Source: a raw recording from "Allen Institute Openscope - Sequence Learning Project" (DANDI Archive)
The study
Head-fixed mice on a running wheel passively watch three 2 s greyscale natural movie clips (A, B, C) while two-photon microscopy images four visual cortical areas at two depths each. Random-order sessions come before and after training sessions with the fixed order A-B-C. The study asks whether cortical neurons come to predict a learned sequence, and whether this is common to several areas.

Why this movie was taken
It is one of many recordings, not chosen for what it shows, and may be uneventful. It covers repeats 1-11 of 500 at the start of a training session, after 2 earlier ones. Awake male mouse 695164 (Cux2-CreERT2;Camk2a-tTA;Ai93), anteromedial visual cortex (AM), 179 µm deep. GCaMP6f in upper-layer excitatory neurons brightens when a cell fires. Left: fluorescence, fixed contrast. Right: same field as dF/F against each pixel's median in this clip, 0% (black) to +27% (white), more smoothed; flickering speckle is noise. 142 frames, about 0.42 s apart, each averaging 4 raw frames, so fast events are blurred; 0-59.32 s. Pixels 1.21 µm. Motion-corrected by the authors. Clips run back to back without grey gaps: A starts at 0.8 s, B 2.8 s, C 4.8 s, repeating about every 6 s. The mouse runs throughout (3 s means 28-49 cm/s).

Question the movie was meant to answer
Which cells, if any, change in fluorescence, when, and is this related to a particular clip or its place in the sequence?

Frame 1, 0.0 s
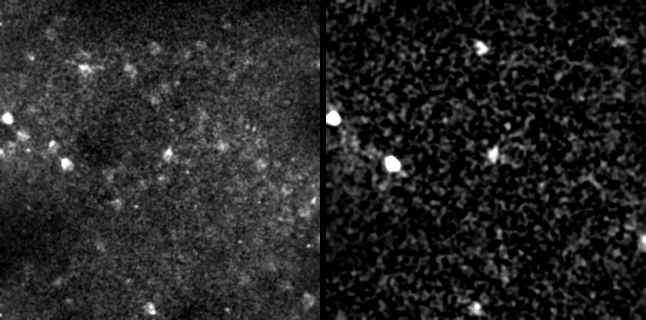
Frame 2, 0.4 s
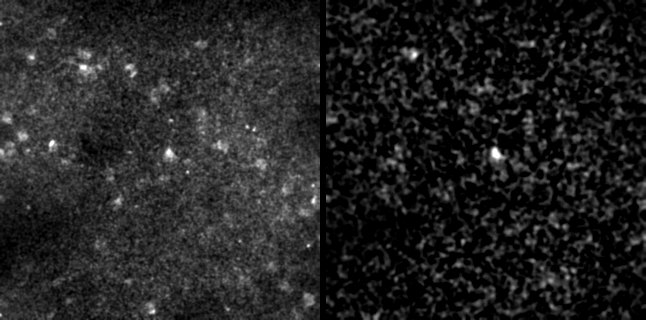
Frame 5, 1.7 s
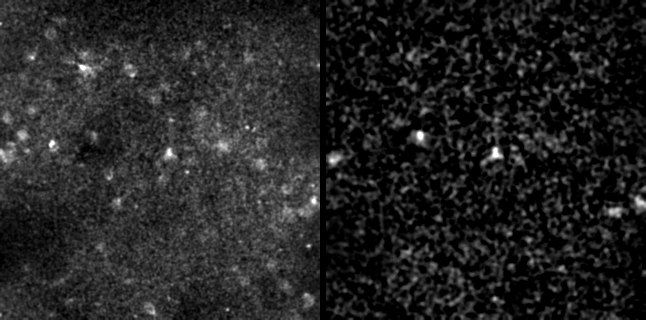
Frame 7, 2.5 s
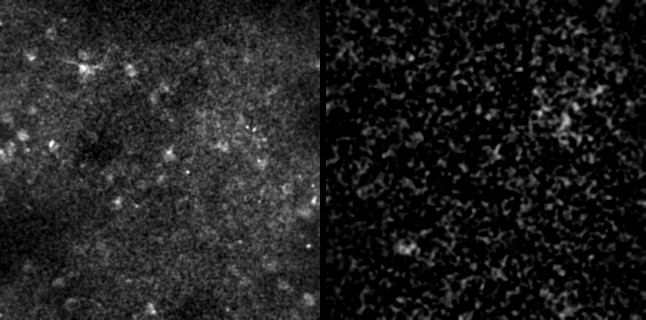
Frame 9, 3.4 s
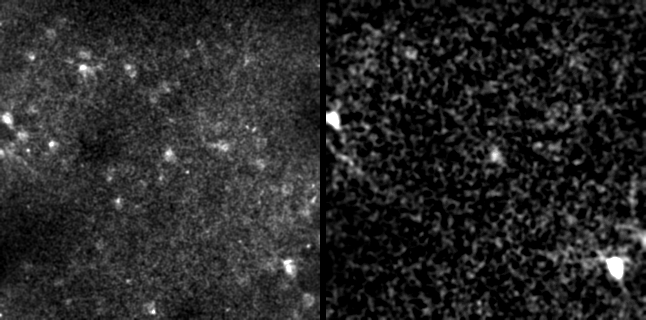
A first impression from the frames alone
The C-locked neuron seems to lose its B response during the minute while keeping its C response. Seen in the frames and notes: the cell fires about 1.0-1.3 s into all ten C presentations that reached this point, one of them weak. Its events about 1 s into B are strong at 9.7 and 16.0 s, weak at 27.8 and 34.1 s, and not noted in later Bs, while C events at 42.1, 48.0 and 53.9 s stay strong. Inference: selectivity for C over B may sharpen within one minute, through adaptation of the weaker drive or a fall in arousal-related gain at session start. The shared delay of about 1 s, with one A event at 1.3 s (20.2 s), also raises the idea of tuning to time since clip onset, weighted by clip.

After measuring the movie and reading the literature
Secondary movie-clip response varies; fading not shown
One mouse visual-cortex neuron brightened in all ten sampled showings of clip C but in only six of ten showings of clip B, and although its two biggest B responses came early, ten showings do not demonstrate that the B response was being lost.

The tests that would decide this, the B and C responses over all 500 repeats and at other session starts, cannot be run here. The trend tests that could be run on ten repeats came out against a steady loss of the B response.

The cell is real and C-locked. Its soma brightens in 10 of 10 sampled C presentations, about 1 s after onset, by 12-47%. In A it passes 10% once in ten. In B it fires at the same delay but unreliably: -1, 22, 34, 2, 9, 10, 7, 9, 3, 1%. Two of ten are strong, four weak, four absent. The strong ones have the C footprint (correlation 0.84), the weak ones a poorer match (0.50) and the last two none (0.01).

This is not a progressive loss. B was silent at repeats 1 and 4, and small rises remain at about 40 and 46 s. B has no significant trend (rho -0.14, p=0.70), half-minute difference p=0.16, B-versus-C interaction p=0.43, selectivity index rho 0.02. A smooth decline over 2-4 repeats would usually have been detected (93% in a simple model; 65% at 8 repeats).

Several measurements lean the other way. No B passes 10% after repeat 3; repeats 2-10 give rho -0.57, p=0.11; the two largest lie in the first three (chance 0.067, post hoc); after removing running and repeat 1 the fall reaches p=0.03, also post hoc. Evidence that weak late Bs exceed A is modest (p=0.021 late only, 0.052 overall).

Could processing have made the pattern? Drift is at most 0.06 px and the focus proxies are steady. Averaging four raw frames can change a peak 1.6-fold in a model transient, and C peaks do follow frame phase (rho 0.80, p=0.01), so peak sizes are imprecise. B peaks do not follow it (rho 0.13), and 1.6-fold cannot turn 34% into 2%. The one-minute excerpt is the main limit: early clustering may vanish or reappear later.

A falling gain at session start is plausible. Bright pixels fell about tenfold and one neighbour faded in all clips, though two others did not. The cause is untested, and the silent first B is unexplained by it.

On two other days the registered field shows one event and none from this cell, but the mouse was mostly still and the plane may differ.

The nearest paper opened, PMC8397750, already describes timed, stochastic movie episodes whose gains vary separately within one neuron. What would be new, loss of one within a minute, is not shown. The claim covers one cell in one movie.

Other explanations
1. State- or start-dependent gain acting mainly on the weak drive, about 19%. For: bright dF/F pixels fall from 33 to 3-4 per 10,000 between the first cycle and the second half-minute; neighbour (169,155) loses responses above 10% in all clips (A 3 to 1, B 4 to 0, C 3 to 0, first five against later; B rho -0.84, p=0.002 among 27 uncorrected tests); B follows 3 s running speed (rho 0.67, p=0.034, uncorrected). Against: running link falls to 0.49, p=0.21, without repeats 2-3; C keeps 4 of 4 late responses; first B is silent when the field is most active; (93,136) and (31,109) do not fade.
2. Clip-specific adaptation that sharpens selectivity, about 8%. For: repeats 2-10; residual after running, without repeat 1, rho -0.72, p=0.03, post hoc. Against: residual with all repeats rho -0.35, p=0.33; silent first B; flat index; two earlier training sessions.
3. Artefact, about 5%. Drift is at most 0.06 px in all ten blocks, whole field and locally, with a 2 px control recovered; whole-field median falls 1.5%; quiet soma/neuropil ratio has no trend (1.03-1.06). Early B footprint matches C (0.84); weak B only 0.50. Frame averaging is in the observation checks below in the full report.

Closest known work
Nearest: PMC8397750 (Xia et al. 2021; passages opened). Mouse V1 neurons answer repeated natural movie clips in sparse, timed but stochastic episodes; gains of different episodes of one neuron vary separately across weeks. Same: one episode's amplitude varies while another's persists. Different: V1, weeks, populations; here AM, one cell, one minute. Left as new: only a possible within-minute loss, which is not established.
PMC9481246 (Sadeh and Clopath 2022; passages opened): arousal and running explain much change between movie repeats, also within blocks. Neuropixels populations; supports rival 1.
PMC8397766 (Marks and Goard 2021; passages opened): natural movie drift across sessions, trials averaged.
PMC10849505 (abstract only): multi-day sequence learning in V1 L2/3.

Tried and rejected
Could not be run: the full 500 repeats, other session starts of this cell, full-rate traces, pupil. Run: three ROI sizes; peak, integral and mean; Spearman, permutation, interaction and selectivity tests; removal of repeat 1; running covariate; footprints; drift, focus proxy and frame-phase checks; detection power; eight other active spots; the registered field on two other days. Two earlier drift attempts failed or were cut off; a check replaces them. Withdrawn from my first draft: that this is the only C-locked soma, since (183,200) also passes 10% in C in 3 of 9 and in no A or B.

